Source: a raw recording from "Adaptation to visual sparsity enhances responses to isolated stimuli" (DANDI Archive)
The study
The authors image genetically targeted neurons of the motion-vision pathways in the optic lobe of living, head-fixed Drosophila viewing light and dark patterns. They ask whether and how these neurons adapt to stimulus sparsity, that is, whether contrast changes are rare and isolated or dense.

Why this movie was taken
It is one of many recordings across cell types and flies, not chosen for what it shows, and may be uneventful. A female, 2-7 days old, expresses GCaMP6f (brighter = more calcium) in L3 lamina neurons, postsynaptic to photoreceptors (listed genotype +; UASGC6f/+; 0595/+). One optic-lobe plane, 930 nm excitation. Top: fluorescence. Bottom: difference from each pixel's median in this clip (grey none, white brighter, black dimmer). First minute (0 to 59.69 s) of 15 min; 195 frames, each averaging 4 raw frames, about 0.31 s apart at the stated 13 frames/s (the file also carries a conflicting rate of 3). Background subtracted, smoothed, fixed contrast; no motion or bleaching correction added to the authors' alignment. Stimulus identity and times, scale and orientation are not recorded. Speckle is photon noise; paired black and white edges may be tissue motion; faint stripes may be stray stimulus light.

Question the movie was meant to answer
Does calcium in L3 neurons change during visual stimulation, and if so where, when and in which direction?

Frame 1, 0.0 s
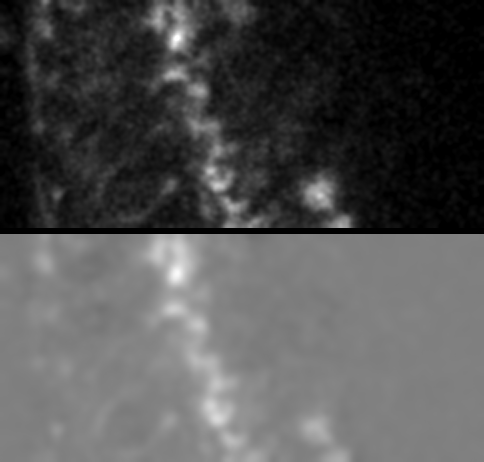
L3 neurons carry luminance information from the fly's photoreceptors into the medulla. Photoreceptors release histamine in light, which opens chloride channels on lamina neurons. In other work, L3 therefore hyperpolarizes and loses calcium in light, and depolarizes and gains calcium when light dims. Unlike more transient lamina cells, L3 holds a sustained signal that reports how dark the scene is, and passes it mainly to OFF but also to ON pathways. Each visual column has one L3, whose axon ends in medulla layer M3. The beaded chain crossing this plane is probably a row of those terminals, neighbouring beads sampling neighbouring points in space. The compact round profiles beside it could be cell bodies or other labelled processes; their identity is uncertain. The experiment asks whether these calcium signals depend on how sparse contrast changes are.

At the start, GCaMP6f in almost the whole chain is above its median for the minute, strongest at one end, so calcium is probably elevated across many columns together. That would fit a dark field before the stimulus, releasing L3 from histamine inhibition. However, the round profiles are also above median, so bleaching from a bright start or a small shift in focus could contribute. Later frames must separate these.

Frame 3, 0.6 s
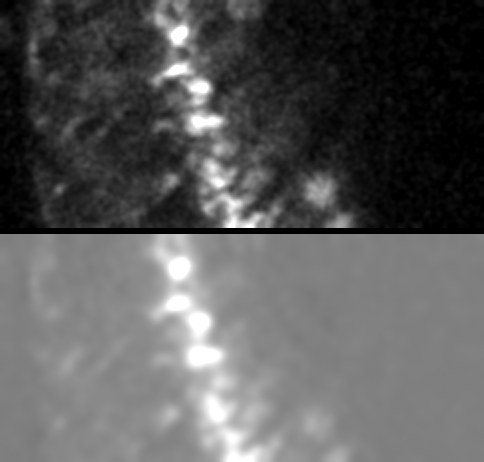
The L3 terminals are loading calcium. GCaMP6f climbs steeply in most of the chain within the first 0.3 s and somewhat further by 0.6 s. The two lower of the four strong upper-middle beads gain most, more than doubling, the terminals below them gain less in absolute terms, and the curved upper end of the row hardly changes. That pace suits voltage-gated calcium entry read out through GCaMP6f. The likeliest cause is dimming just before or at the start: photoreceptors release less histamine, L3 depolarizes, and its terminals release more transmitter onto medulla partners. The dimming itself is not visible, because stray screen light in the cell-free background does not change across these frames, so this remains a guess. The uneven gain could mean that columns saw different darkening, but the strongest beads reach the display's ceiling, which hides part of their rise.

The large round profile does not brighten with the chain, so bleaching or a general brightness change cannot explain the rise. A few thin processes appear beside the chain, so a small focus shift may contribute. The opening level was therefore not a steady dark plateau, as the first note suggested, but probably the foot of this rise.

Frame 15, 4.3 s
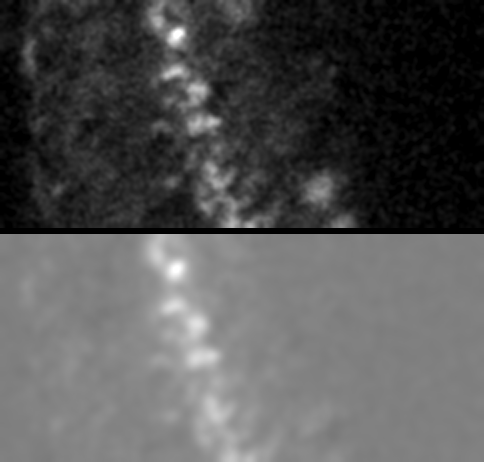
The L3 terminals are giving up the calcium they gained, slowly at first and then in a clear step. GCaMP6f is near its peak at about 0.9 s and then declines along the whole chain, by about 15 percent in the two upper strong beads and 30 percent in the lower ones and lower terminals by about 4 s. The large round profile fades by nearly a fifth over the same time, so early bleaching or a similar general loss could account for much of the slow phase. The rest would fit L3's sustained but decaying response to dimming, as calcium channels inactivate or photoreceptor input readjusts. Returning light is unlikely before 4 s, because stray screen light in the cell-free background stays low and flat.

The step is different. Stray light rises from 4.0 to 4.3 s and the whole chain drops by 4.3 s while the round profile hardly changes, so renewed histamine inhibition is the best explanation.

The terminals do not fall equally: the uppermost strong bead stays brightest, whereas the two lowest strong beads lose more. Part of that bead exceeds the display's ceiling, so its loss is underestimated. All the terminals remain above their median, so L3 has not yet reached its usual level.

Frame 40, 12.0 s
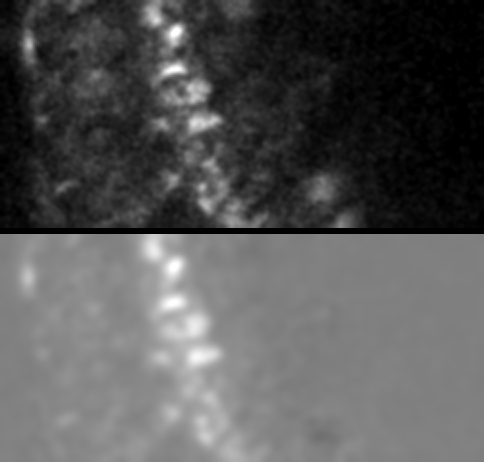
The L3 terminals empty and reload calcium in a regular two-second cycle, in step along the row. GCaMP6f bottoms near 4.9, 6.8 to 7.1, 8.9 and 11.1 s and peaks near 5.5, 7.7, 9.8 and 11.7 s. Stray screen light in the cell-free background cycles at the same rate. It rises near 4, 6, 8 and 10 s for about a second, each calcium fall follows within a few tenths of a second, and each reload begins once the stray light drops. A screen flashing about one second on and one second off therefore probably drives the cells: in light, histamine inhibits L3 and calcium entry shuts off, then darkness lets the cells depolarize and reload. Spontaneous activity would not be expected to keep step with screen light.

The large round profile dims slowly by nearly a fifth without following the cycle, so neither bleaching nor unstable excitation explains the swings. Fine processes beside the chain, the edge strand and two broad profiles between the row and the tissue edge rise and fall with the terminals, so they probably also report L3 calcium. The step down at 4.3 s was the first of these light-phase falls.

Emptying is incomplete in each cycle, most of all in the uppermost strong bead, whose troughs stay about twice its median. By 12.0 s the next fall is starting in the lower terminals first, so columns differ in timing or decay.

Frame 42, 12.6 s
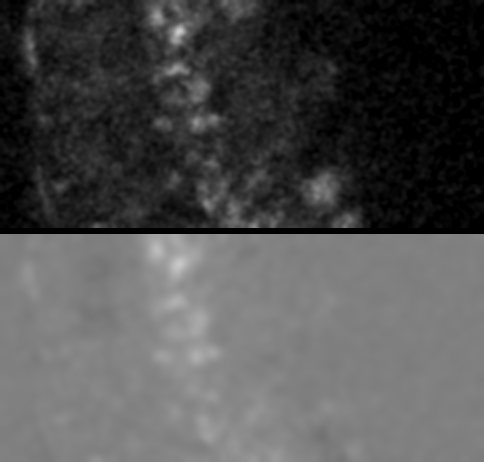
The L3 terminals are unloading calcium again, quickly and along the whole row. GCaMP6f begins to fall by 12.3 s. By 12.6 s the lower strong beads and lower terminals have lost about two thirds of their signal above median, the larger drop coming in the second step. This approaches the speed at which GCaMP6f itself lets go of calcium, so calcium entry has probably almost shut off while pumps and buffers clear the rest, unlike the slow taper after the first rise. Returning light, with histamine opening chloride channels and hyperpolarizing L3, is the likeliest cause, because stray screen light in the cell-free background rises again from 12.0 s, on the two-second beat.

The lower terminals come closest to median, whereas the uppermost strong bead keeps more than half of its excess, perhaps because it started higher or because its column decays more slowly. The large round profile holds its place and brightens slightly, arguing against a general loss of excitation or tissue movement. A fine strand showing at the lower tissue edge leaves a small focus change possible, but that cannot easily explain a fall along the entire row.

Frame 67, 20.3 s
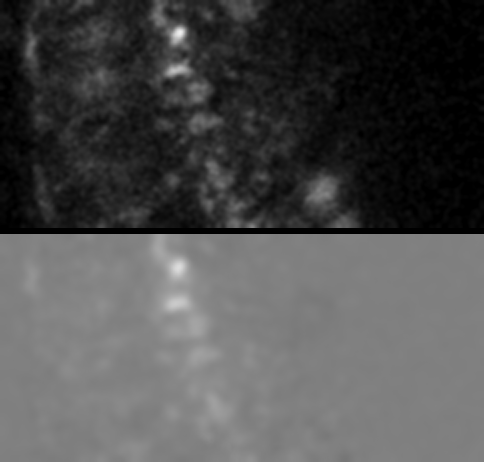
The L3 terminals go through two more cycles of loading and emptying, then hold calcium for the rest of this stretch. GCaMP6f bottoms near 12.9, 15.1 and 17 s and peaks near 13.8 and 15.7 s, each fall again following a rise of stray screen light. From about 17.2 s the stray light stays low, the row reloads by 17.8 s, and it remains elevated through 20.3 s. Lasting darkness would do this, because without histamine inhibition L3 keeps signalling rather than only marking the change. This is the sustained luminance response known for L3 [PMC8967382].

The columns now differ. Between 11.7 and 18.2 s the peaks of the lowest strong bead shrink by about half, while the uppermost strong bead loses only about a tenth. During the dark hold the lower terminals also give up a larger share of their calcium than the two uppermost strong beads. Neighbouring columns may receive different luminance, or their responses may adapt and decay at different rates; the frames cannot say which. The large round profile stays steady, so a general loss of light is unlikely, though a slow tilt in focus is possible.

The strand at the tissue edge rises and falls with the terminals, so it is probably a calcium-reporting L3 process rather than the sign of a focus shift I suggested at 12.6 s.

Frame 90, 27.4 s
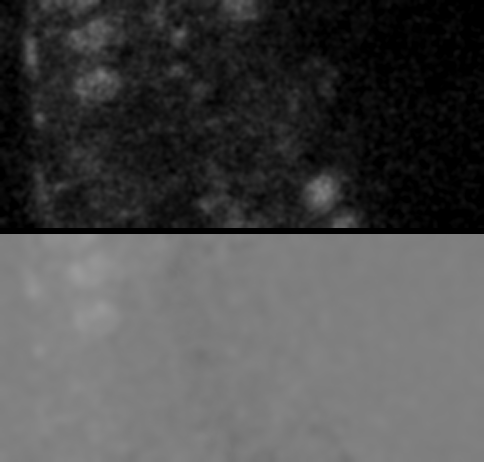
The L3 terminals empty their calcium and then stay low, the first prolonged quiet spell since the cycling began. Stripes of stray screen light appear in the empty background at 21.2 s and persist. GCaMP6f falls along the row from 21.5 s and reaches its median by 22.8 s even in the two uppermost strong beads, which had held it longest. It shows no recovery there through 27.4 s. Calcium entry has probably remained shut off for about five seconds, as expected when a lit screen keeps L3 under histamine inhibition. The large round profile stays bright, so lost excitation or bleaching is unlikely.

At 27.4 s the two broad rounded profiles between the row and the tissue edge brighten by about two thirds. The edge strand and the curved upper end of the row rise too, while the other terminals do not. The tissue has not moved, and these same profiles rose and fell with the terminals during the flicker. They are therefore more likely other L3 compartments gaining calcium than structures drifting into focus.

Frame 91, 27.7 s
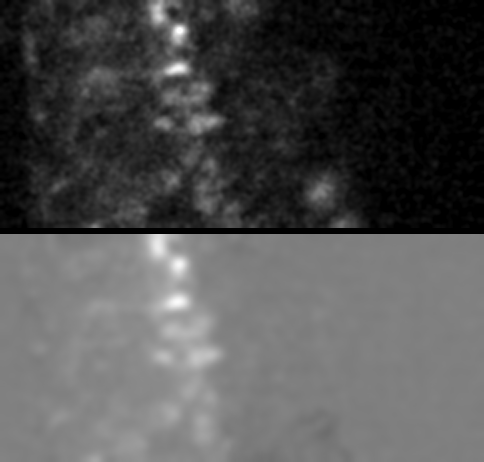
The L3 terminals reload with calcium almost at once, ending their quiet spell, and they do so from the upper end of the row downward. Within one 0.3 s step, GCaMP6f in the curved upper end and the two upper strong beads jumps three- to sixfold. The two lower strong beads rise less, and the lower terminals have only begun. The broad profiles next to the row's upper end had already brightened one step earlier, so the rise passes through labelled L3 compartments in order.

Dimming would do this: histamine release falls, L3 depolarizes and calcium channels open. Because neighbouring columns sample neighbouring points in space, an ordered rise suggests a dark edge or bar moving across the eye. Fixed delays between columns remain possible. Stray stripes do not fall as low as they did in the dark phases, so local darkening fits better than a wholly dark screen.

The compact round profile dims a little, but neither it nor the edge strand moves more than slightly. Focus may alter amplitudes, yet it would not easily produce so large and ordered a rise.

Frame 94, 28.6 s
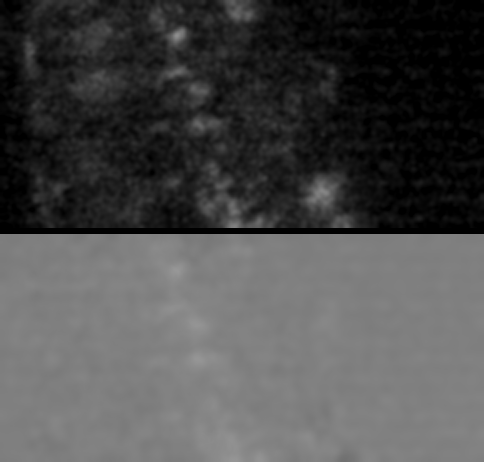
The L3 terminals complete a brief calcium pulse that passes down the row and empty again within about a second. At 28.0 s the lower strong beads and lower terminals load strongly while the curved upper end is already losing signal. By 28.3 s most of the gain has gone, and by 28.6 s only a weak remainder persists. The lag between the upper and lower ends is about 0.3 s. Gain at one end with loss at the other is what a narrow dark bar or edge sweeping the eye would produce: columns ahead depolarize as returning light restores histamine inhibition behind it. A single dark flash of the whole screen fits less well, because stray stripes never fall fully to their dark-phase level and soon strengthen.

The fall approaches GCaMP6f's own decay, so calcium entry has probably largely shut off. The row keeps its shape and the large round profile stays bright and moves only slightly, so the order and the fall are probably calcium rather than tissue settling into focus. The uneven gain at 27.7 s was therefore a matter of timing: the lower columns were late, not weak.

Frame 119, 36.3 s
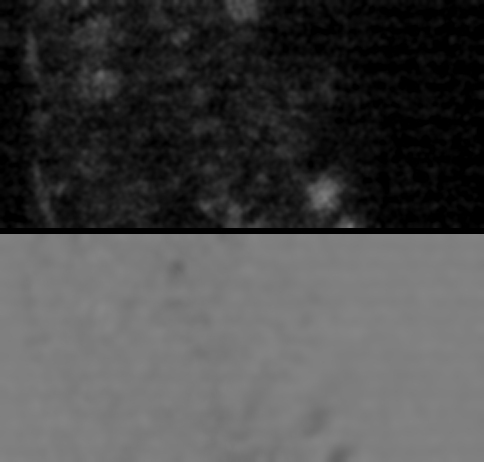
The L3 terminals finish emptying and settle into a second, longer quiet spell. GCaMP6f in most of the row is back near its median by 29.8 s, and no reload occurs at any moment through 36.3 s. Calcium entry has probably stayed low for more than six seconds. Stripes of stray screen light persist in the empty background, as expected if a lit screen keeps L3 under histamine inhibition. Low calcium is therefore the state of the terminals in light, with the pulses as upward excursions from it.

The level is not quite flat. It sinks gradually along the whole row, most obviously in the uppermost strong bead, so that by about 34 s all the terminals lie below their median. The slow fall begins by about 30 s, while the tissue is still steady, so residual calcium may still be leaving the terminals in sustained light; slow focus drift remains possible. A brief tissue shift at 35.1 to 35.4 s, which also dims the compact round profiles and displaces the edge strand, deepens the dip only for a moment.

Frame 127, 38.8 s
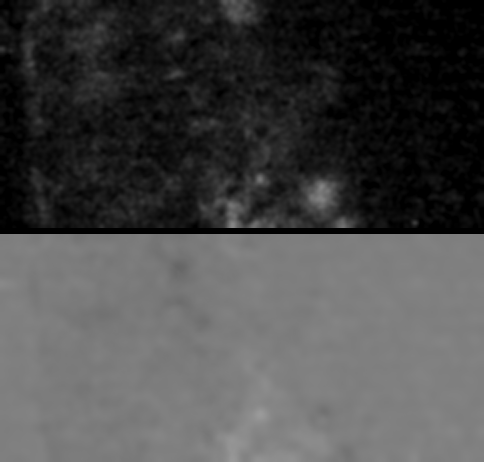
The L3 terminals stay quiet until 38.5 s, extending their low-calcium spell to nearly nine seconds while stripes of stray screen light persist. That still fits sustained light holding L3 under histamine inhibition. At 38.8 s, GCaMP6f rises within one 0.3 s step in the lowest terminals, to about 1.7 times its level, in a small neighbouring bead, and in diffuse processes toward the large round profile, where it doubles. The strong upper beads do not join in.

This is probably the first calcium entry of a new reload, in columns that darkened before the others. The large round profile keeps its brightness, and the tissue shifts only slightly, less than it did at 35 s without any such rise. Different processes moving into focus are therefore a weaker explanation, though one frame cannot exclude them.

The uppermost strong bead remains below median throughout, and the other beads sit below theirs too. The dip was therefore not just the passing jolt at 35 s; modestly lower calcium or lasting drift could explain it.

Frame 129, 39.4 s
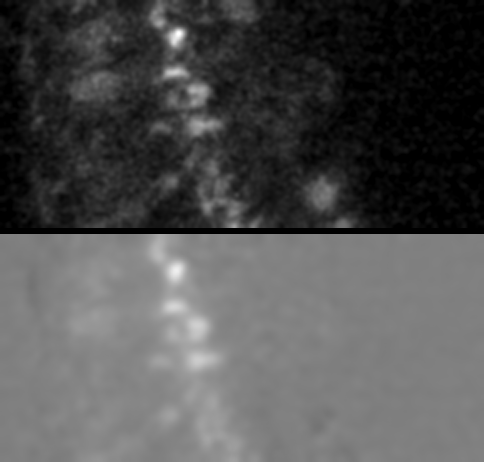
The L3 terminals reload with calcium one after another, in a sequence running from the lower end of the row to the upper. The faint lower rise at 38.8 s is followed by strong GCaMP6f in the lower terminals and the two lower strong beads at 39.1 s, while the upper ones have only begun. By 39.4 s the upper terminals have loaded too, the uppermost strong bead most strongly, and the lower ones are already dimming.

Because neighbouring terminals sample neighbouring points in space, a dark edge or bar moving across the eye could release successive columns from histamine inhibition in this order. The order is the reverse of the pulse at 27.7 to 28.0 s, so a fixed delay in each column cannot explain both. Opposite directions of motion can.

The two broad profiles brighten at 39.4 s together with the neighbouring upper terminals, as expected if they are L3 compartments looking at the same part of the scene. Stripes of stray screen light remain in the background, so the screen as a whole is probably still lit.

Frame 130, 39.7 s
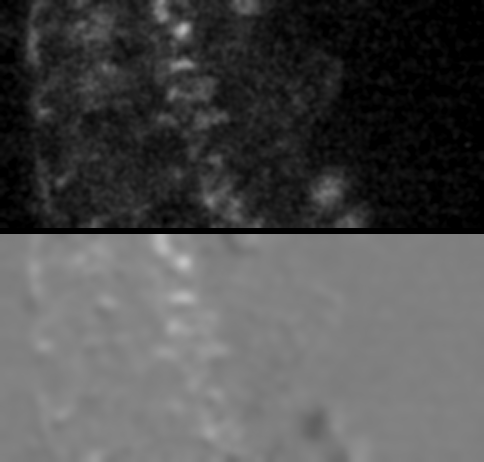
The L3 terminals are already unloading the calcium they have just gained, so this reload is another brief pulse of about a second. GCaMP6f falls along the whole row within 0.3 s, but unequally. The two lower strong beads lose most of their gain, about four fifths. The upper strong beads lose roughly half yet stay clearly above median, and the curved upper end keeps most of its gain. Columns that loaded early are therefore emptying early, as expected if a dark bar or edge passed along the row and returning light restored histamine inhibition behind it. A uniform dark flash with fixed column delays is unlikely after the opposite order at 27.7 s.

The tissue also moves: the row, the large round profile and the edge strand shift together by about a third of a bead spacing or less. The round profile dims somewhat and shows paired edges, so displacement and a little defocus probably exaggerate the fall in the strong beads. The unloading speed is therefore uncertain, although the order from lower to upper end survives when the beads are followed to their shifted positions.

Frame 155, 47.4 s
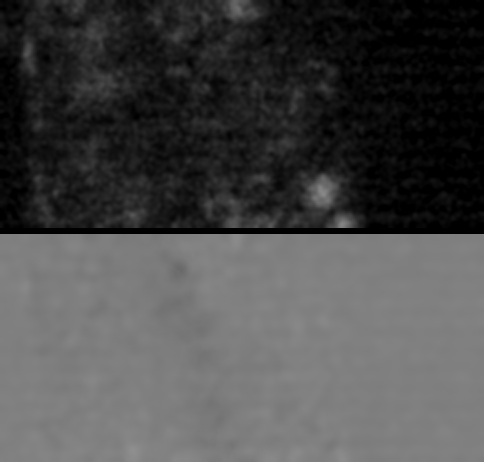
The L3 terminals finish emptying and enter a third long quiet spell. GCaMP6f is back at its median or below by 40.9 s, even in the uppermost terminals that still held calcium at 39.7 s, and no reload occurs at any moment through 47.4 s. Because the signal stays low once the tissue has settled, the fall at 39.7 s was largely real unloading. Stripes of stray screen light persist in the empty background, which fits a lit screen keeping L3 under histamine inhibition.

The whole row, not only the uppermost strong bead, lies below its median by about 41 s, at much the same level it had just before the pulse. The terminals have therefore returned to their own light-adapted floor rather than undershooting it. They then stay roughly level, so resting calcium has mostly stopped creeping down. The dip looks deepest in the uppermost strong bead partly because that bead is brightest. Fine processes near the large round profile come and go around 44.9 to 46.2 s as that profile dips slightly, so small focus changes continue, but it stays bright and strong general bleaching is unlikely.

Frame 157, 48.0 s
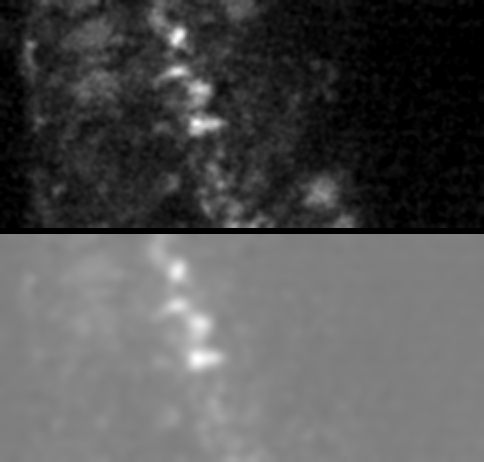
The L3 terminals end their third quiet spell by reloading one after another, again from the lower end of the row to the upper. At 47.7 s GCaMP6f is strong in the lowest terminals and only beginning to rise in the two lower strong beads, while the uppermost remains below median. By 48.0 s all four strong beads are heavily loaded and the lowest terminals have lost much of their gain. This repeats the sequence at 38.8 to 39.4 s, so a dark edge or bar crossing successive columns now looks more likely than chance focus changes or a uniform flash with column delays. Stripes of stray screen light continue near their quiet-spell strength, so the darkening is probably local while the screen as a whole stays lit.

The large round profile stays nearly constant and in place, so focus change is small. The broad profiles roughly double at 48.0 s, together with the neighbouring upper terminals, which supports reading them as L3 compartments that see the same part of the scene. The upper beads reappear sharply in place, so substantial focus loss probably did not cause their earlier dip.

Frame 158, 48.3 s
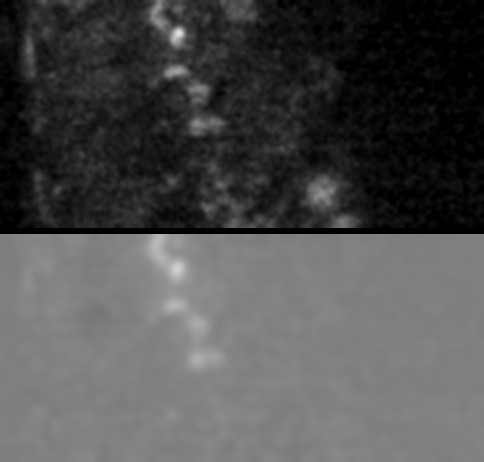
The L3 terminals pass their calcium pulse further along the row, with those that loaded first emptying first. GCaMP6f is back near median in the lower terminals. Within 0.3 s the two lower strong beads lose about two thirds of their gain, the next one nearly half and the uppermost less than a third, while the curved stretch beyond that, at the row's upper end, still gains slightly. Simultaneous loss and gain in neighbouring columns is hard to get from one uniform flash, so a dark bar or edge sweeping the eye is a better fit: returning light probably restores histamine inhibition behind it while columns ahead are still depolarizing.

The broad profiles fade to about median in the same step. The beads and the edge strand keep their positions and the large round profile stays steady, so little of this is likely to be focus. The unloading is probably real calcium clearance, and the broad profiles probably empty as L3 compartments in the same way. Their gain was shorter-lived than that of the upper terminals beside them.

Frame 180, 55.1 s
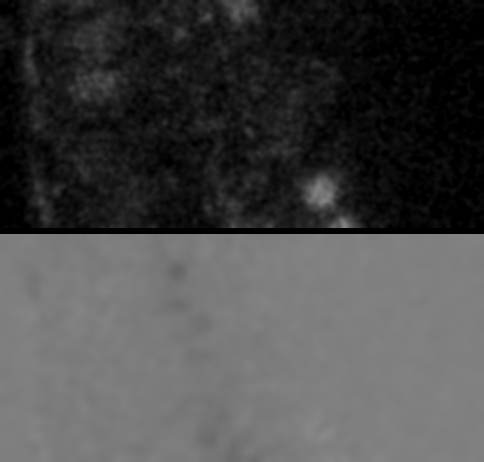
The L3 terminals finish emptying and enter a fourth quiet spell. GCaMP6f is back near or just below median along the row by 49.5 s, including the upper end that was still gaining at 48.3 s, so the pulse has cleared every column. No reload occurs at any moment through 55.1 s, and stripes of stray screen light persist. A lit screen holding L3 under histamine inhibition again fits.

By about 50 s the whole row sits below its median, at nearly the same floor it occupied before the pulse, so this is a return to the light-adapted resting level more than a new undershoot. From there the upper strong beads sink only slightly further. The dip shows most in the uppermost strong bead because it is brightest. The fast phase is probably calcium clearance once entry shuts off. The remaining slow decline may be residual calcium leaving under steady inhibition, or slow focus drift. The broad profiles stay visible, and the large round profile holds its place and brightness, so general bleaching or a large focus shift is unlikely.

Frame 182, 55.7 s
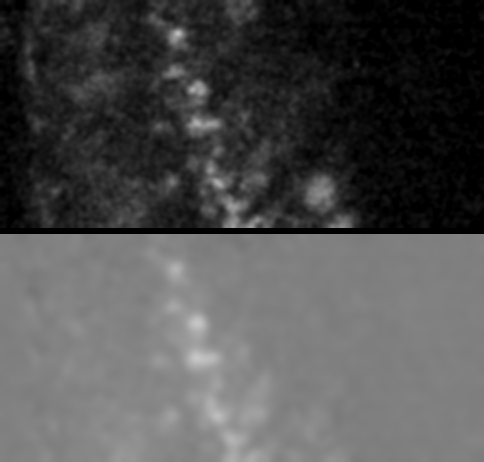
The L3 terminals end their fourth quiet spell by reloading in the opposite order to the last two pulses, now from the upper end of the row to the lower. At 55.4 s GCaMP6f has risen at the upper end and in the upper strong beads, while the lower terminals are still below median. By 55.7 s the two lower strong beads and the lower terminals are loaded, and the very upper end is already losing signal. A dark bar or edge crossing the eye in the reverse direction would lift histamine inhibition in this order, as at 27.7 s. Fixed column delays would not reverse.

The broad profiles brighten with the upper terminals, then fade, while the edge strand and large round profile hold position. They now lead or accompany the upper end whichever way the pulse travels, which strengthens the reading that they are L3 compartments gaining calcium for neighbouring columns. Stripes of stray screen light remain, so the darkening is again probably local.

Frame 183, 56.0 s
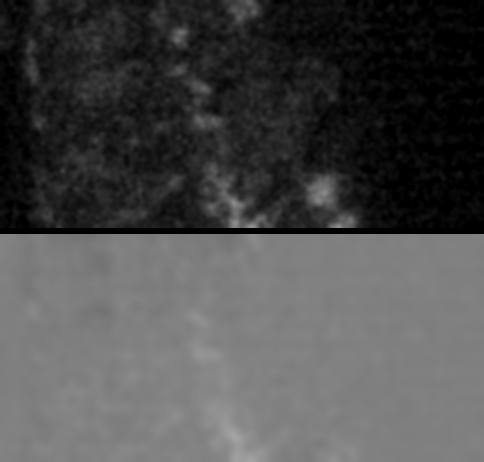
The L3 terminals are now unloading calcium in the order they loaded it, from the upper end of the row to the lower. Within 0.3 s, GCaMP6f returns to about median in the two upper strong beads. The two lower strong beads lose most of their gain but stay somewhat above median, and the lowest terminals hold the clearest remainder. Emptying therefore follows the same reversed path as the reload at 55.4 to 55.7 s. This strengthens the case for a narrow dark bar crossing the eye in the opposite direction to the two previous pulses, with returning light probably restoring histamine inhibition behind it.

A thin oblique process stands out beside the lower terminals, probably a fine L3 branch still holding calcium or coming into focus, and the broad profiles fade to below median. The large round profile remains bright and both it and the edge strand stay in place, so focus change is small and most of the fall is probably calcium leaving the terminals.

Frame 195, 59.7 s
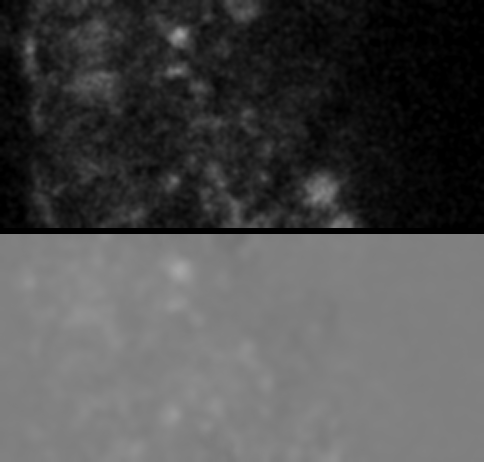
The L3 terminals finish emptying, return to their low resting level, then reload together in a weaker, more sustained way. GCaMP6f falls below its median along the row by 56.9 s, but only to the floor it held before the pulse, so this is a return to rest rather than an undershoot.

At 57.8 s the stripes of stray screen light vanish and stay gone, and in the same 0.3 s step signal rises in every part of the row, in the fine processes, the edge strand and the broad profiles. It peaks around 58.2 to 58.5 s. A simultaneous rise along the whole row, unlike the travelling pulses, fits the whole screen going dark and releasing all the columns from histamine inhibition at once. Signal in the lower beads and terminals then sinks by a fifth to a third from its peak by 59.7 s, while the uppermost strong bead stays clearly elevated.

The rise reaches only about two thirds of the level in the dark hold after 17.8 s. Less input, adaptation during the long lit period or slow focus drift could each explain that. The steady large round profile argues against a change in excitation.

